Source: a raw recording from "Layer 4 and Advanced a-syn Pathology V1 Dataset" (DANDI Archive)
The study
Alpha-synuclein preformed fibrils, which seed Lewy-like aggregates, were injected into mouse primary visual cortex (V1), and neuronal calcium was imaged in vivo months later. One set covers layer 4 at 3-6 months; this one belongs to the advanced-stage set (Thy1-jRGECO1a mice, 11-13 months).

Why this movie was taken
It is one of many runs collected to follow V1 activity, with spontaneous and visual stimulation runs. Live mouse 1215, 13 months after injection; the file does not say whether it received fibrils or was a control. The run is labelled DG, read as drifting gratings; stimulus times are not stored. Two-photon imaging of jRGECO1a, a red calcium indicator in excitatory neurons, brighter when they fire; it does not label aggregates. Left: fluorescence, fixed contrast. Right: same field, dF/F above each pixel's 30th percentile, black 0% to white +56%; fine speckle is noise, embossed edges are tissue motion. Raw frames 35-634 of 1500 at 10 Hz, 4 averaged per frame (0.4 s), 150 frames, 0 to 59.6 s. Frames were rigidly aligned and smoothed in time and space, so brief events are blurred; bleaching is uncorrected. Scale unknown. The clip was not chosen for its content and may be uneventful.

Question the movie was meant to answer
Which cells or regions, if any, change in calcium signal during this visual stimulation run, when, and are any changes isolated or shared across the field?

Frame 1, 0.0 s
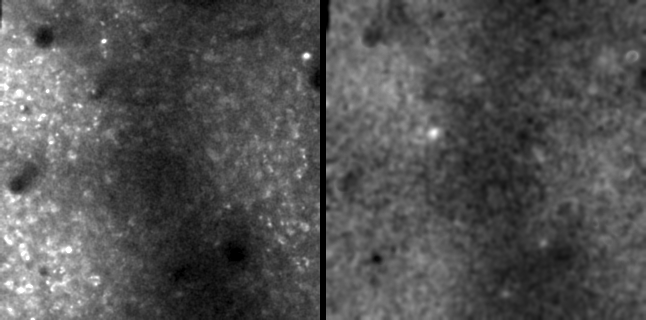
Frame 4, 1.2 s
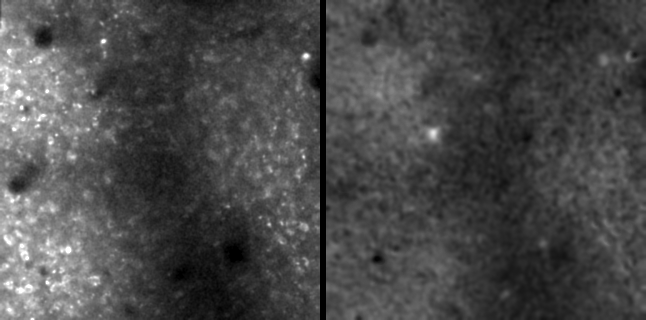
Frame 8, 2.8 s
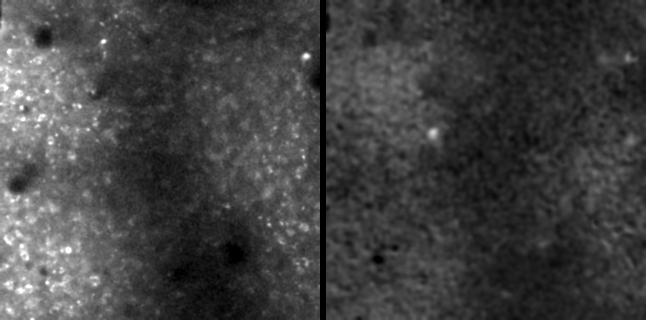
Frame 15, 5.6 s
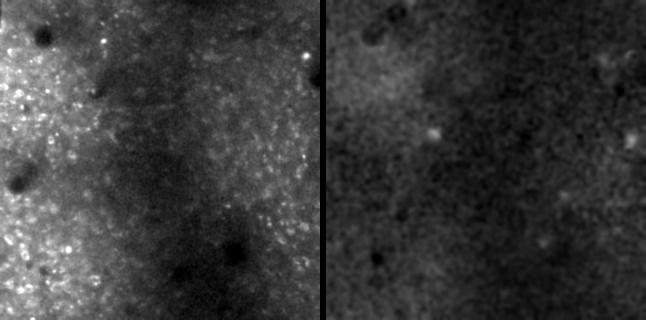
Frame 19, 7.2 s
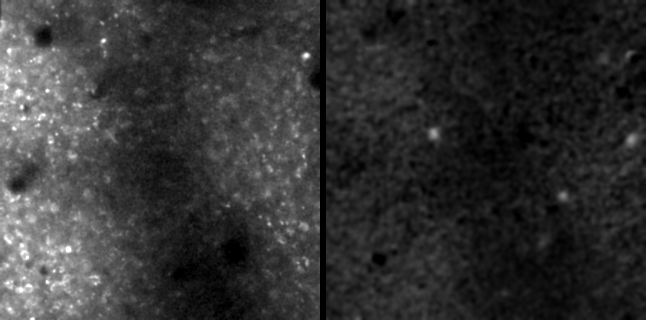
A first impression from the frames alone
A bounded neuropil territory switches on and off repeatedly as one block. Seen: the same patch is raised at, for example, 13.6 to 15.2, 20.4, 27.2, 32.0 and 40.4 to 40.8 s, and absent at 17.6, 23.6, 28.8 to 30.4 and 38.8 s. The notes give changes of about 5% within roughly a second. Its outline repeats, and the vessel profile stays dark inside it when it is on, as expected if the signal comes from indicator-bearing tissue. The intervals look irregular rather than clock-like. Inference: pooled axonal and dendritic input, perhaps retinotopic drive by some gratings. Few visible cells inside the patch switch with it, so either input is preserved while somatic output is sparse, or the active cells lie out of plane. Haemodynamic absorption or local brain bulging near the vessel are alternatives.

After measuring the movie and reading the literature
Flickering patch is probably a shadow, not signalling
In one recording of one mouse's visual cortex, a patch about a quarter to a third of the image wide brightens and dims by about 8% every 5 to 9 seconds, and because 20 of 21 bright spots in it change proportionally more than the tissue around them, unlike in three regions with a 4-second rhythm that probably follows the visual stimulus, a changing optical shadow explains it better than nerve fibres switching on and off, although no blood vessel was shown to cause it.

No calcium-independent channel, surface-vessel image or stimulus record exists here, so the cause cannot be tested directly, and the one available vessel test failed to show dilation. What follows concerns one patch in one clip of one mouse.

The first reader saw upper-left cortex brighten and fade as a block and read it as pooled axonal and dendritic input. The patch is there: a component analysis given no frame choices finds it, and six of six chosen transitions give overlapping maps of about 8%. It is not a two-state switch; levels form one hump and the edge is graded. Cycles run 5-9 s, and no true period beats a coloured-noise null.

What kind of light change is it? Neuropil calcium should make bright spots change proportionally less than their surroundings; a shadow lying over a diffuse background should make them change more. In the patch 20 of 21 spots change more than their rings, and by similar fractions. In three regions of another mouse that carry a 4-s rhythm, presumably the grating cycle, only 8 of 38, 5 of 31 and 6 of 59 do. Simulated shading gives 38 of 45. Pixel change is proportional to brightness as in the simulation (r 0.78 and 0.79) and less so in the three regions (0.34-0.47). The patch also ignores the 4-s rhythm (4% of variance).

Several measurements do not help or go against this. That every spot rises is not telling: so do all spots in the comparison regions. Fine texture falling twice as fast as the mean fits shading, but a tile with active cells does likewise, and the 4-s signal is texture-free in only one movie of six. Patch spots lack the brightness-gain relation of simulated shading. The in-plane vessel looks larger when the patch is dim, but a synthetic shadow creates most of that effect, and two other vessels show nothing. Red light is less absorbed by blood. Extra loss at the finest scale suggests some defocus.

I favour a changing optical transmission (about 0.75), more likely vascular than not. The pace suits vasomotion, and two-photon GFP imaging in V1 describes a 'putative blood vessel shadow' and patchy calcium-independent changes. Against that paper little is new beyond an apparent example with a red indicator and a simple check. Dense synchronous calcium in neuropil and almost every cell remains possible (about 0.15).

Display scaling did not make the patch; smoothing may have made its flanks symmetric, and the 60-s excerpt limits claims on rhythm. None of five other movies shows a comparably clear patch, and the same-session run cannot be registered to it. Slow regional brightness in this clip should not be read as neuropil activity without a reference channel.

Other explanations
Neuropil calcium alone, as proposed (about 0.05). For: few-% amplitude, bounded area, retinotopic drive plausible. Against: predicts spots changing less than their rings; 20 of 21 change more.
Synchronous calcium in neuropil and nearly all cells of the patch (about 0.15). For: would also raise texture; spot contrast slopes are heterogeneous (Q 37 on 19 df); brightness-gain correlation lacks the simulated-shading value. Against: uniform fractional change, proportionality to brightness, no 4-s locking, and none of three comparison regions looks like this. Bright puncta in this indicator are often lysosomal with about 20% lower peak dF/F, though I did not identify puncta as lysosomes.
Axial shift, defocus or local bulging as the main cause (about 0.1, counted in the optical 0.75 only when driven by a vessel). For: finest scales lose most (slope 2.6 versus 1.7-1.8). Against: no spot of 21 goes the other way and the pattern is kept, noise-corrected r 0.994.
Rigid motion, bleaching, display scaling (below 0.03). The early field-wide decay is separate: mean +14%, texture 0-7%.
Drive by some gratings only (within the calcium options): transitions scatter across 4-s phase, but real stimulus times are missing.

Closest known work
Nearest: PMC12119086 (opened). Two-photon GFP imaging in mouse V1 shows calcium-independent brightness changes comparable to sensor signals, heterogeneous and inversely related to vessel cross-section; the caption of Figure 4-figure supplement 3 describes a 'putative blood vessel shadow' (figure not viewed). Same: local, few-% change. Differs: triggered averages with an inert green label. Left as new: only an apparent example in Thy1-jRGECO1a tissue with repeated slow cycles, and the spot-versus-ring check; no new biology.
PMC11023696 (opened): fluorescence 'shadow' follows vasomotion, about 0.1 Hz spontaneous, 0.25 Hz entrained; widefield/fibre.
PMC12361817 (opened): cerebral vasomotion at 0.05-0.25 Hz is patchy and transient in awake mice; speckle imaging.
PMC5519560 (opened): V1 neuropil calcium is grating-driven and coherent to at least 200 um with gentle fall-off; precedent for the proposed reading, no bounded block.
PMC4846379 and PMC6181368 (opened): jRGECO1a lysosomal puncta; the second expects less haemodynamic confound in red.
PMC8643497 (abstract only): cortical alpha-synuclein two-photon study; no such patch in the abstract.

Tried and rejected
Clock-like rhythm: 7.2 s fold does not exceed the AR(2) 95% level. Lock to 4, 8 or 12 s: 4%, 8.5%, 3.9% of variance. Vessel dilation as direct proof: synthetic shading mimics it. Two other in-plane vessels: r -0.25 and +0.15, within null. Lumen brightness of the upper vessel: slope 0.23 (r 0.33), about a quarter of the tissue value, not decisive. Field matching across same-mouse runs failed. Spot sign test: not discriminating (circular-shift null reaches 100% positive; comparison regions all positive). Texture slope as a stand-alone test: not specific. Pattern stability alone: not specific. Field-wide motion-blur frames lower texture everywhere; excluded or regressed in a check.

